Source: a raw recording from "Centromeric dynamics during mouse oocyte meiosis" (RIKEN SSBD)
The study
A collection of confocal time-lapses of mouse oocytes in meiosis, on SUMO, PIAS ligases, Sgo2 and PP2A at centromeres, and on centromeric cohesion. Other oocytes express PIAS1-CENP-C, a dominant-negative PIAS1 (C350S), or that mutant fused to CENP-C.

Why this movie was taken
It is one of several recordings of oocytes expressing mNeonGreen-CENP-C without PIAS1; they probably serve as the comparison for the PIAS1 fusions, but the record does not say so. It was not picked for what it shows and may be uneventful. Left: fluorescence, a maximum projection of 10 planes 2.7 µm apart; green is mNeonGreen-CENP-C (CENP-C is a centromere protein), magenta is H2B-mCherry (chromosomes). Right: transmitted light, middle plane only. Each panel is about 30 µm wide (0.068 µm per pixel). There are 58 frames about 15 min apart, 0 to 857.7 min; 7 are missing and black. The stage at the first frame and any treatment times are not recorded. Jumps of the whole field are probably the microscope re-centring. Images are smoothed, gamma 0.8, with fixed contrast per channel; bleaching is uncorrected, and depth is lost in the projection.

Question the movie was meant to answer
In an oocyte expressing CENP-C without PIAS1, how do the chromosomes and the CENP-C signal behave over time, and does the oocyte progress through meiosis?

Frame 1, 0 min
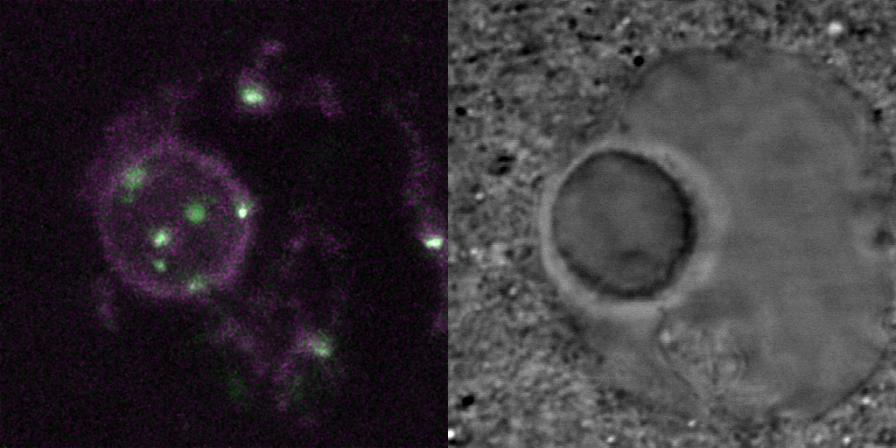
The system is a fully grown mouse oocyte held in, or only just leaving, prophase I arrest. Its nucleus, the germinal vesicle, is still intact: smooth nucleoplasm about 23 µm across excludes the granular, organelle-rich cytoplasm and holds one compact nucleolus about 10 µm wide. H2B-mCherry shows chromatin wrapped around that nucleolus, with looser strands elsewhere in the nucleus. This resembles the "surrounded nucleolus" arrangement, which in other work marks transcriptionally quiet oocytes competent to mature.

The oocyte carries 20 bivalents, each a pair of homologues joined by crossovers and cohesin. mNeonGreen-CENP-C marks their centromeres, but only about ten foci are visible, on the nucleolar shell and on outlying chromatin. Mouse centromeres lie near chromosome ends and probably share these foci as clusters, although overlap in the projection also lowers the count.

In mouse oocytes generally, high cAMP keeps CDK1 inactive. When CDK1 activates, the envelope breaks down, chromosomes condense, and CENP-C helps build kinetochores that attach to the spindle. Separase then cleaves arm cohesin while Sgo2-PP2A protects centromeric cohesin, so homologues part and sister chromatids stay together until meiosis II.

The recording asks whether an oocyte with CENP-C lacking PIAS1, a SUMO ligase, follows this course. Nothing yet shows that resumption has begun.

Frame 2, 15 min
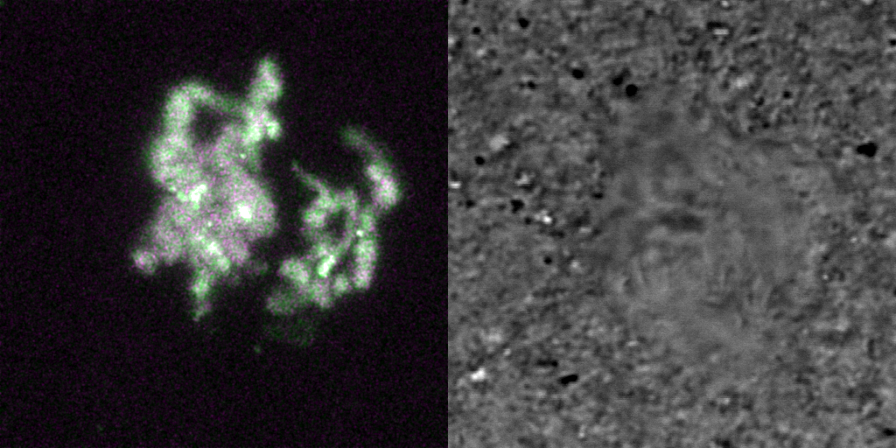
The oocyte has resumed meiosis: within about 15 min it has undergone germinal vesicle breakdown. The smooth boundary of the nucleus and the compact nucleolus are gone, and granular cytoplasm has closed in on a smaller, ill-defined clear patch. CDK1 has probably become active, since in mouse oocytes it drives lamina disassembly, nucleolar dispersal and condensin-dependent compaction.

The faint perinucleolar shell and loose strands of chromatin have become thick, bright H2B-mCherry threads and loops. They form a large mass and a smaller group, probably reflecting the earlier split between nucleolus-bound and outlying chromatin. This is not homologue segregation.

mNeonGreen-CENP-C still forms bright foci but now also coats the chromosome arms, where little was visible before. Envelope breakdown may have let a cytoplasmic pool of expressed CENP-C reach chromatin, with excess binding outside centromeres; altered chromatin affinity is another possibility. Compaction alone could raise both signals, but may not explain so sharp a gain.

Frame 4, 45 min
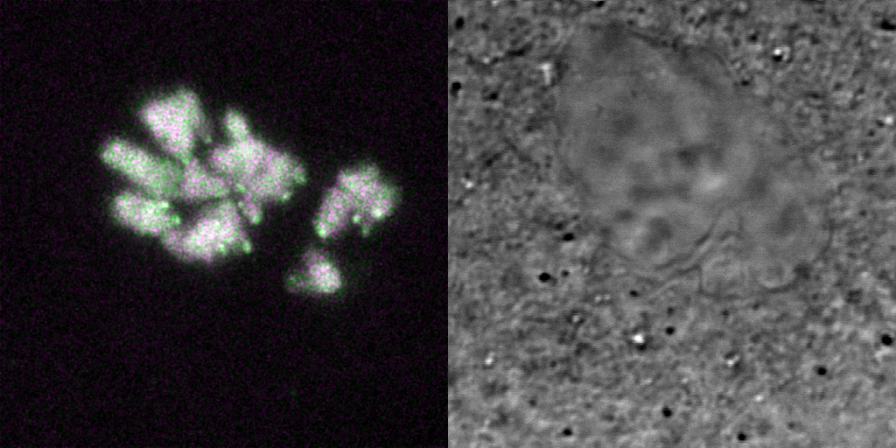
The oocyte is in early prometaphase I: its chromatin is compacting into discrete bodies. The H2B-mCherry threads and loops shorten and thicken by 30 min, and by 45 min they are smooth-edged blocks and rods about 2–3 µm wide. Condensin probably drives this, with cohesin and crossovers holding the homologues together. Fewer than 20 bodies can be separated, so some probably contain several overlapping bivalents.

The large mNeonGreen-CENP-C foci have given way to smaller dots, many at chromosome tips, as expected for near-terminal mouse centromeres. The prophase clusters are probably coming apart, leaving centromeres free to build separate kinetochores. Several dots face the gap between the chromosome groups; microtubule pulling could explain this, but no spindle is visible. CENP-C still coats the arms.

Around the chromosomes, the organelle-poor zone now has a clear border with folded lines, probably collapsed envelope or ER membrane. So organelles had invaded less completely than I suggested at 15 min.

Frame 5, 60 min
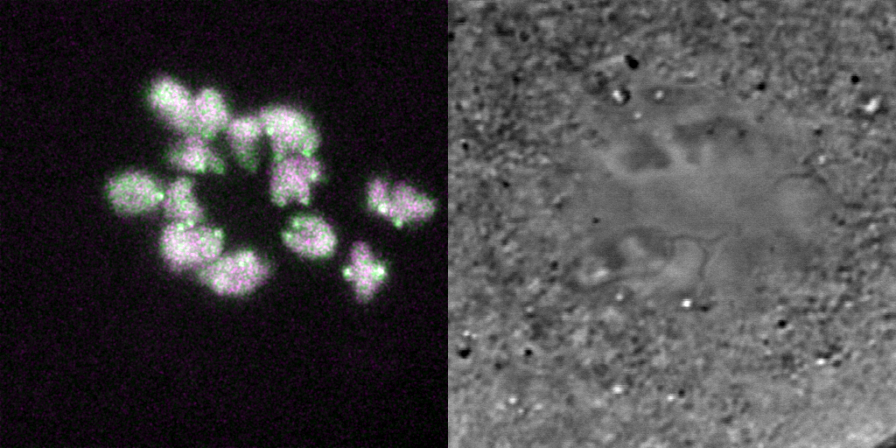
The bivalents are separating and spreading around a chromatin-free centre, as early prometaphase I oocytes do when a spindle starts to assemble. The tangled mass of 45 min has become about a dozen rounded, smooth-edged bodies. Most form a ring about 15 µm across around a gap some 5 µm wide, with two bodies still outside it. Several CENP-C dots face the gap.

In other mouse oocytes, microtubules gather into a central ball; kinetochores orient toward it while motors on the arms push chromosomes to its surface. That probably explains the ring, but microtubules are unlabelled, and a projection can make a shell look like a ring.

One outlying body is cross-shaped, with CENP-C dots on opposite sides, as expected for a bivalent whose homologous centromeres point apart; whether they are attached to microtubules is unknown. CENP-C still coats the arms. The organelle-poor zone has lost much of its sharp border, though some folded membrane remains, so the nuclear remnant is probably still dispersing.

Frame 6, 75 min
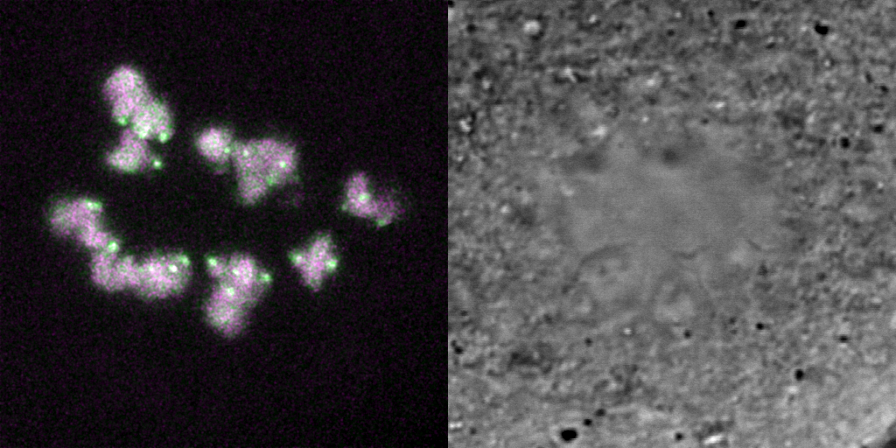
The oocyte is opening its chromosome ring, probably as a growing microtubule mass pushes the bivalents outward. The chromatin-free centre has widened from about 5 µm to an elongated space roughly 6 by 13 µm, and the bodies around it form an open arc that now includes the two former outliers. In other mouse oocytes, polar ejection forces on the arms drive this spread while kinetochores still face inward.

mNeonGreen-CENP-C dots are now sharper and many sit on the gap-facing edges. A few project beyond the H2B-mCherry-labelled body, and one nearly stands clear of it, as if microtubules were pulling on the centromere; stable attachment cannot be judged. The cross-shaped bivalent keeps its dots on opposite sides.

CENP-C on the arms has weakened relative to both the dots and H2B, so the excess is probably leaving the arms or moving to centromeres; bleaching or focus could contribute. Membrane folds in the organelle-poor zone are fainter, consistent with continued dispersal of the nuclear remnant.

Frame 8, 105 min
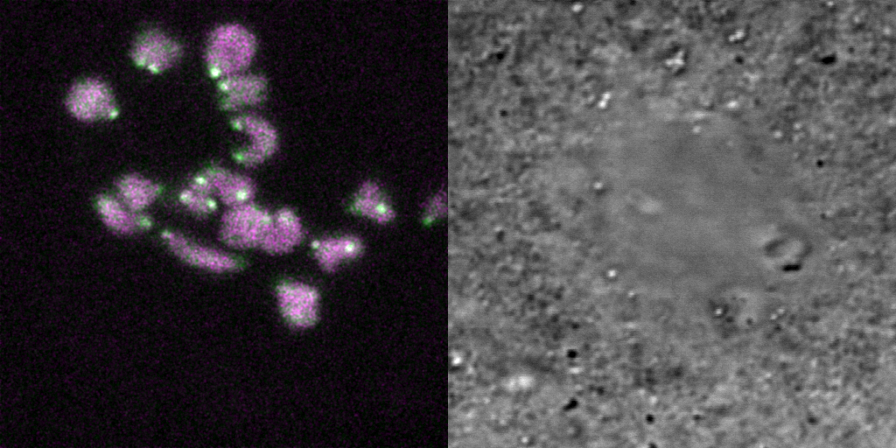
The oocyte is still in prometaphase I, and its bivalents are becoming separate units without yet gathering into a plate. The clumps of 75 min have resolved by 105 min into about 16 bodies scattered over a broad, irregular arc, with one cut off by the field edge, so not all 20 can be counted.

Two shapes now show how bivalents are built. One is a U with CENP-C dots at both tips facing the chromatin-free space and its arms bowed outward, which fits kinetochores held toward microtubules while arm motors push away. Another is a slender rod about 6 µm long with CENP-C at each end, probably homologous centromeres pulled apart while crossovers and cohesin hold. Side-on viewing could exaggerate this, and stable biorientation is unproven.

CENP-C on the arms has fallen further relative to H2B while the dots stay bright, strengthening the case for loss from the arms rather than defocus. The membrane folds have gone, but the organelle-poor zone persists.

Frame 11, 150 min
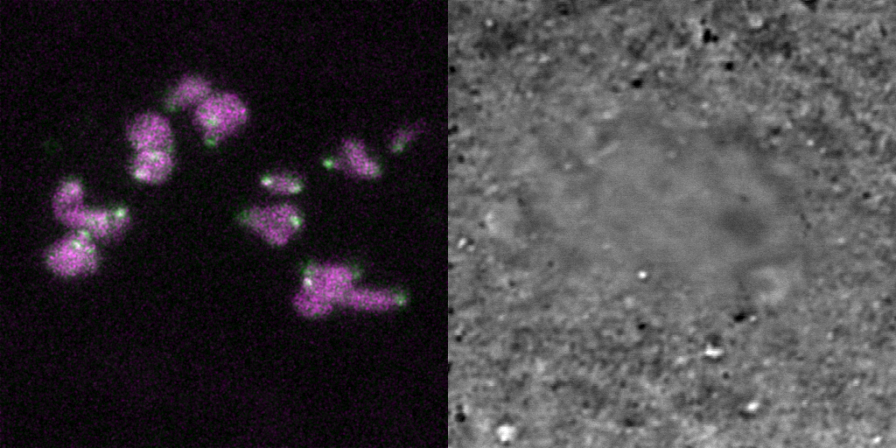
The oocyte remains in prometaphase I: its bivalents are being pulled and repositioned but have not formed a plate. At 120 min several lie stretched and roughly parallel, up to about 6 µm long, with CENP-C at one or both tips. Shared alignment suggests that microtubules pull homologous centromeres apart along a common direction while crossovers and cohesin hold, though no spindle is labelled.

That order does not last. By 135 min most chromosomes occupy two groups across a wide gap, and by 150 min they form a looser arc around a space about 8 µm wide. Attachments are probably still being made and lost, as in other mouse oocytes at this stage. This is not anaphase: bodies in the right-hand group still carry CENP-C at both ends, so those homologues remain joined.

Only about a dozen bodies are distinguishable, probably through overlap and chromosomes lying outside the imaged volume. CENP-C on the arms keeps falling, by about a quarter relative to H2B since 105 min, so excess protein is still leaving the chromatin. Some dots also look dimmer, so bleaching or depth may contribute.

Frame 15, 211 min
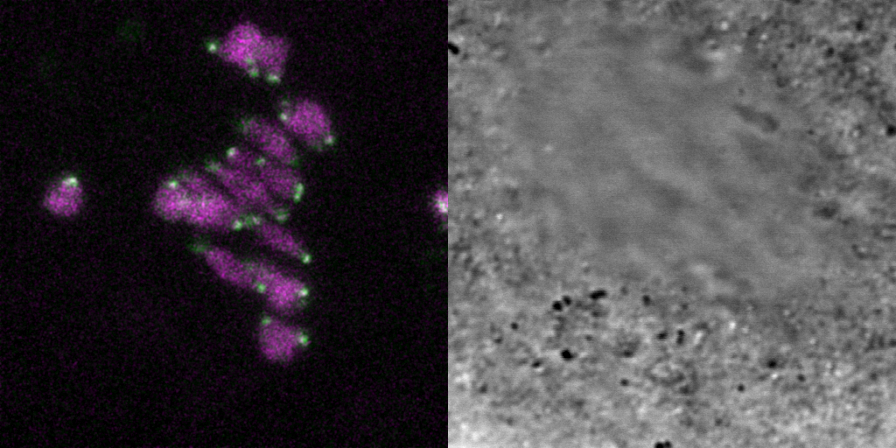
The oocyte is moving from scattered prometaphase toward a metaphase I plate, as its bivalents biorient and then congress. By 181 min many are stretched rods about 5 µm long with CENP-C at both ends, all lying nearly parallel; unlike the brief alignment at 120 min, this order persists. The rods then draw together, and by 211 min most form an oblique, still ragged band. Alignment before gathering suggests that kinetochores first capture microtubules from opposite poles, then motors and fibre dynamics bring the bivalents to the spindle middle, while crossovers and arm cohesin resist the pull.

In transmitted light the organelle-poor zone now shows faint streaks parallel to the bivalents, probably spindle fibres and the first sign of a spindle axis here.

Congression is incomplete: one body lies on each side, over 10 µm from the band's centre, and the fully visible one carries CENP-C on one side only. They may be unaligned bivalents near the poles. Homologues have not separated.

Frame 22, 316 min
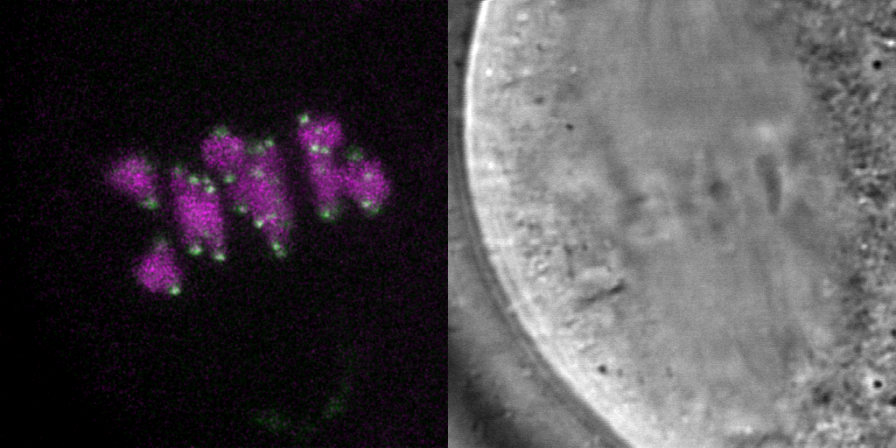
The oocyte has brought most bivalents into a metaphase I plate, though it is still loose, and its spindle now probably lies near the cortex. The right-hand outlier noted at 211 min was a clump of several bivalents, with at least five CENP-C dots by 241 min. By 286 min it is gone from view and a broad plate has formed. The clump probably congressed, although missing frames hide the move and it could have left the imaged volume.

Bivalents in the plate keep CENP-C at opposite ends, so biorientation continues while crossovers and arm cohesin hold homologues together. By 316 min the plate has gaps, and one lower body shows CENP-C mainly at one side, so alignment is incomplete.

Streaked, organelle-poor cytoplasm extends on both sides of the plate, as a bipolar spindle would produce. Faint CENP-C patches, almost absent from the H2B channel, lie beyond the chromosomes at both ends of the bivalents' long axis by 226–241 min; by 286 min the one still in view is a broad crescent about 15 µm from the plate. They probably mark the poles, though autofluorescent material gathered there would look alike. The cell edge is now about 6 µm from the nearest chromosome. Actin-driven migration could explain this, but stage re-centring obscures the path, and the spindle lies roughly alongside the cortex rather than pole-first.

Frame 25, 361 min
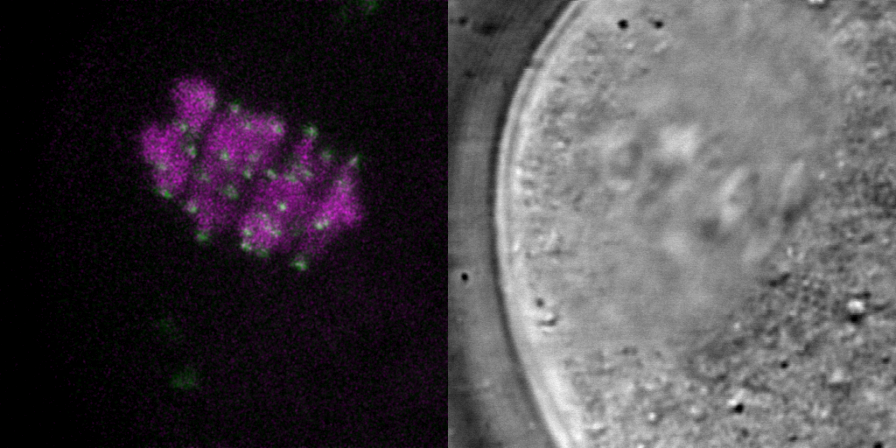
The oocyte is consolidating its metaphase I plate while the spindle turns as a unit. The two bodies at the plate's cortical end have joined it and the gaps have closed by 361 min, so congression has advanced. Bivalents still carry CENP-C at opposite tips, most clearly at 331 min, so the homologues remain joined. Dots also lie across the plate's middle, which suggests imperfect alignment or bivalents overlapping in a tilted plate.

The plate swings by roughly 40°. The faint CENP-C patches beyond it turn with it: one broad crescent is in view at 331 min, a second patch appears on the other side by 346 min, and by 361 min they lie about 28 µm apart on a line parallel to the rods. That is close to the spindle length known from mouse oocytes, which strengthens the case that they mark the poles, with surplus CENP-C or autofluorescent material gathered there.

One presumed pole now looks nearer the cortex than the other. Actin or cortical forces could tilt the spindle this way, but rolling of the whole oocyte may contribute.

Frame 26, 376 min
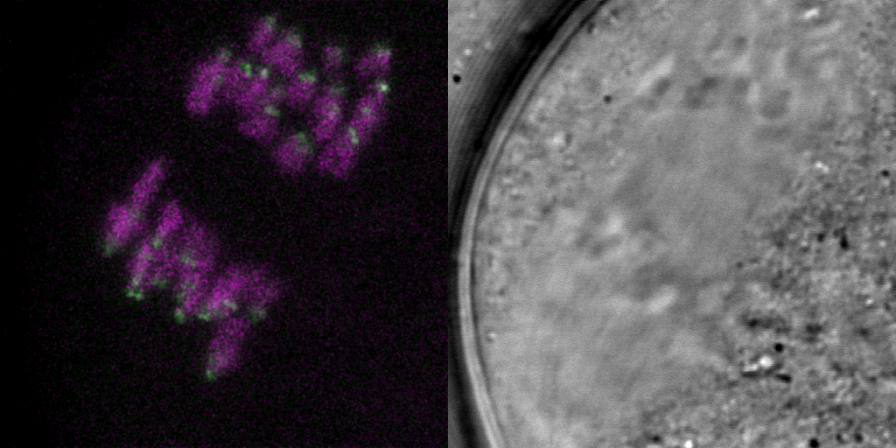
The oocyte has entered anaphase I: within about 15 min the metaphase plate has split into two chromosome groups roughly 14 µm apart, centre to centre, and homologues are moving to opposite spindle poles. CENP-C sits mainly on the pole-facing ends while arms trail toward the gap, most clearly in the lower rods, as expected when kinetochore fibres pull near-terminal centromeres. Spindle elongation probably adds to the separation.

Synchronous release implies that the checkpoint was satisfied and APC/C activated separase, which cleaved arm cohesin. The loose plate at 361 min was evidently aligned enough. Sister chromatids probably stay joined through Sgo2-PP2A protection, though close double CENP-C dots cannot show this.

No chromosome lags in the gap, where smooth, organelle-poor cytoplasm probably contains the central spindle. Overlap prevents confirming 20 chromosomes per group. The division axis still runs roughly alongside the cortex, and no polar body bulge is visible. Anaphase began about 6 h after envelope breakdown.

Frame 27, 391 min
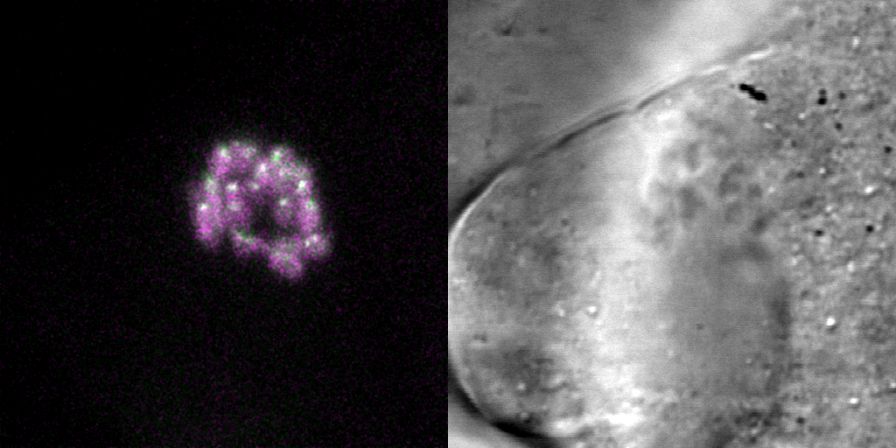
The oocyte is advancing through anaphase I, and its cortex is changing shape. One chromosome set remains in view, packed into a ring about 9 µm across; its partner has probably left the imaged volume as the poles moved apart and the field was re-centred. The smooth, organelle-poor zone extends more than 10 µm from one side of the ring, probably the central spindle leading toward that missing set.

The ring fits chromosomes gathering around the spindle axis, seen obliquely. CENP-C dots are now spread around the whole ring with no clear leading side, unlike the pole-facing dots of 376 min, as expected if the centromeres are viewed partly end-on.

The nearby cortex now bulges into a lobe roughly 18 µm wide. Anaphase spindle signals and actomyosin could be starting polar body protrusion, but the chromosomes are not inside it and no furrow is clear, so a change of view could contribute.

Both labels are brighter, and CENP-C again coats the arms. Compaction and shallower depth probably explain much of the shared brightening, but CENP-C on the arms more than doubles relative to H2B while the dots gain only about a fifth. That favours CENP-C rebinding along chromatin, perhaps as CDK1 activity falls.

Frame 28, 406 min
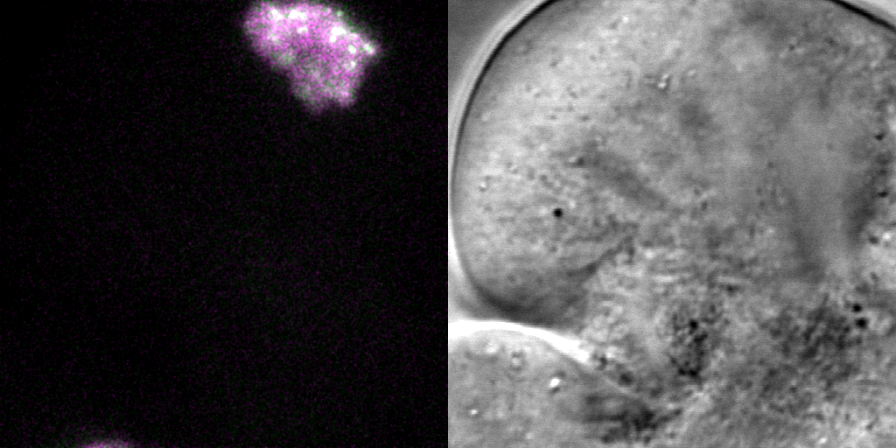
The oocyte is in late anaphase or telophase I, and cytokinesis appears to have begun. Its cortex now folds inward as a cleft beside a rounded lobe about 30 µm across. One chromosome set lies inside this lobe, and the edge of a second H2B-mCherry mass appears beyond the cleft. It is probably the missing partner. The sets are at least about 30 µm apart, versus 14 µm at 376 min, so anaphase spindle elongation has probably carried them far beyond their metaphase spacing.

A cleft between the two sets fits central spindle signals activating RhoA and an actomyosin ring. Only one side of the furrow is visible, and cytoplasm remains continuous beside it, so separation is not shown. Which side will become the polar body is also unclear.

The ring of chromosomes has closed into a dense mass about 9 µm wide. Its CENP-C dots are scattered over the part in view, so centromere leading can no longer be made out at this compaction, while CENP-C remains on the arms.

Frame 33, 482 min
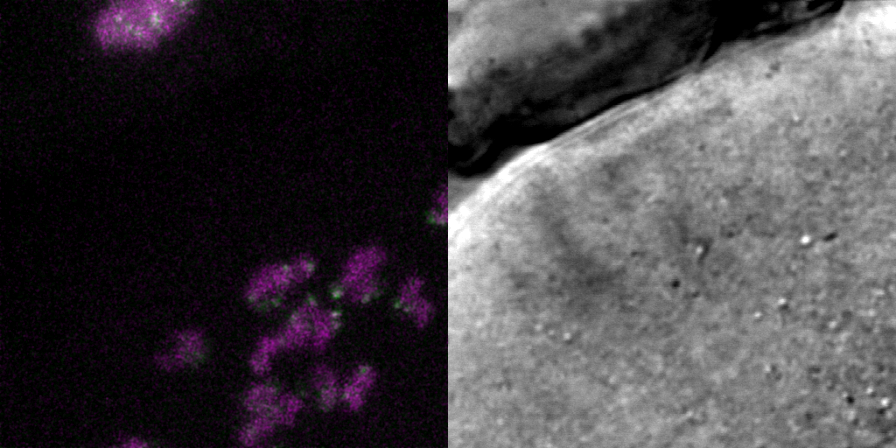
The oocyte has probably completed meiosis I and entered prometaphase II without rebuilding a nucleus. A membrane boundary lies between the two chromosome sets by 436 min. By 482 min a dark gap, probably perivitelline space, lies between the cells, so the upper set is in the first polar body, although the last cytoplasmic bridge cannot be excluded.

The sets then behave differently. Both are compact at 451 min, but by 466 min the oocyte's has come apart into small, lobed bodies, which spread over about 20 µm by 482 min. The polar body's set stays clumped. The bodies are probably dyads, sister chromatids joined by centromeric cohesin protected in meiosis I; several carry CENP-C dots at one end, some facing a neighbour. New cyclin B probably restores CDK1 activity while a second spindle assembles, but neither is labelled.

CENP-C on the oocyte's arms fell to about a third, relative to H2B, between 436 and 451 min, before this scattering. The polar body's equally compact set kept nearly twice as much, and still does at 482 min. Bleaching would affect both sets alike, so this fits release driven by M-phase re-entry in the oocyte and weaker re-entry in the polar body; a difference in depth could contribute.

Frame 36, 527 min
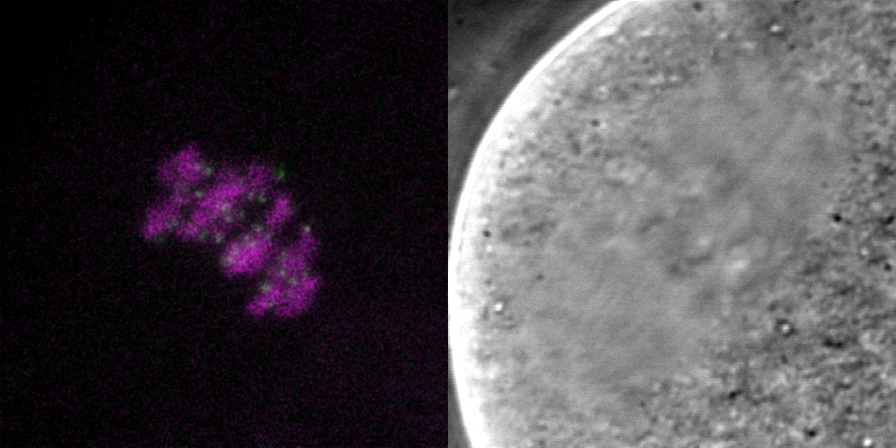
The oocyte has gathered its chromosomes into a metaphase II plate. The bodies still formed a scattered arc at 497 min, then drew into a broad group with one outlier by 512 min and a band about 13–14 by 6 µm by 527 min. About an hour passed between scattering and plate, against some five hours in meiosis I. Dyads probably biorient more readily than bivalents, or spindle components left from meiosis I speed assembly.

CENP-C dots lie mainly within the band while chromatin extends past them, as expected if closely paired sister kinetochores are pulled both ways and arms project outward. The centromeric cohesin that survived meiosis I would resist that pull, though individual pairs cannot be resolved.

Smooth, faintly streaked cytoplasm flanks the plate for nearly 30 µm, probably the second spindle, lying roughly parallel to the nearby cortex. Such spindles normally wait in metaphase II under cytostatic factor (Emi2) until fertilisation, when separase inhibition, rather than robust protection, keeps pericentromeric cohesin intact [PMC12436617]; whether this one arrests is not yet shown.

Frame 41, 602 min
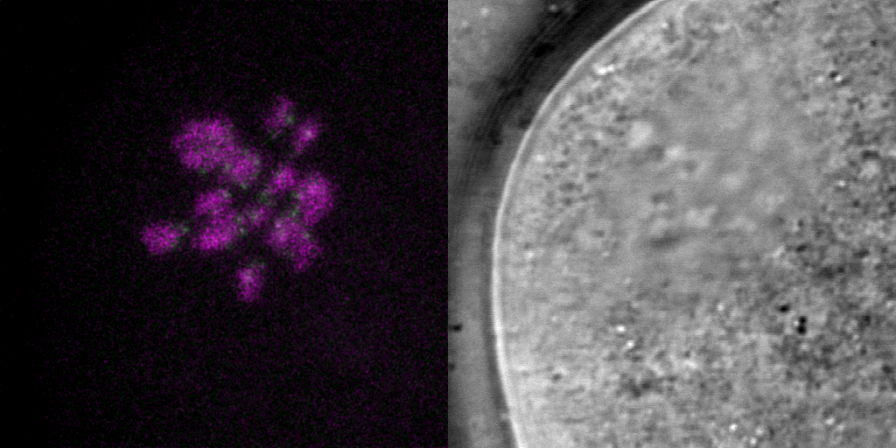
The oocyte holds its sister chromatids together in meiosis II, but its plate is either turning toward end-on view or loosening. One body leaves the band at 542 min and the band is compact again by 557 min, probably as attachments are corrected. The chromosomes then broaden steadily into a rosette about 13 by 14 µm at 602 min, with separate bodies around its rim.

Many CENP-C dots lie toward the rosette's interior or face neighbours, while chromatin projects outward. That is how a metaphase plate looks along the spindle axis, with kinetochores held inside and arms pushed out. The long smooth zones flanking the plate at 557 min have also shrunk, and granular cytoplasm lies where one of them was, so the spindle has probably rotated. Real loss of alignment remains possible, because several rim bodies are well separated and projection hides depth.

No two sets part, so anaphase II has not begun. This fits cytostatic arrest but is too short to establish it.

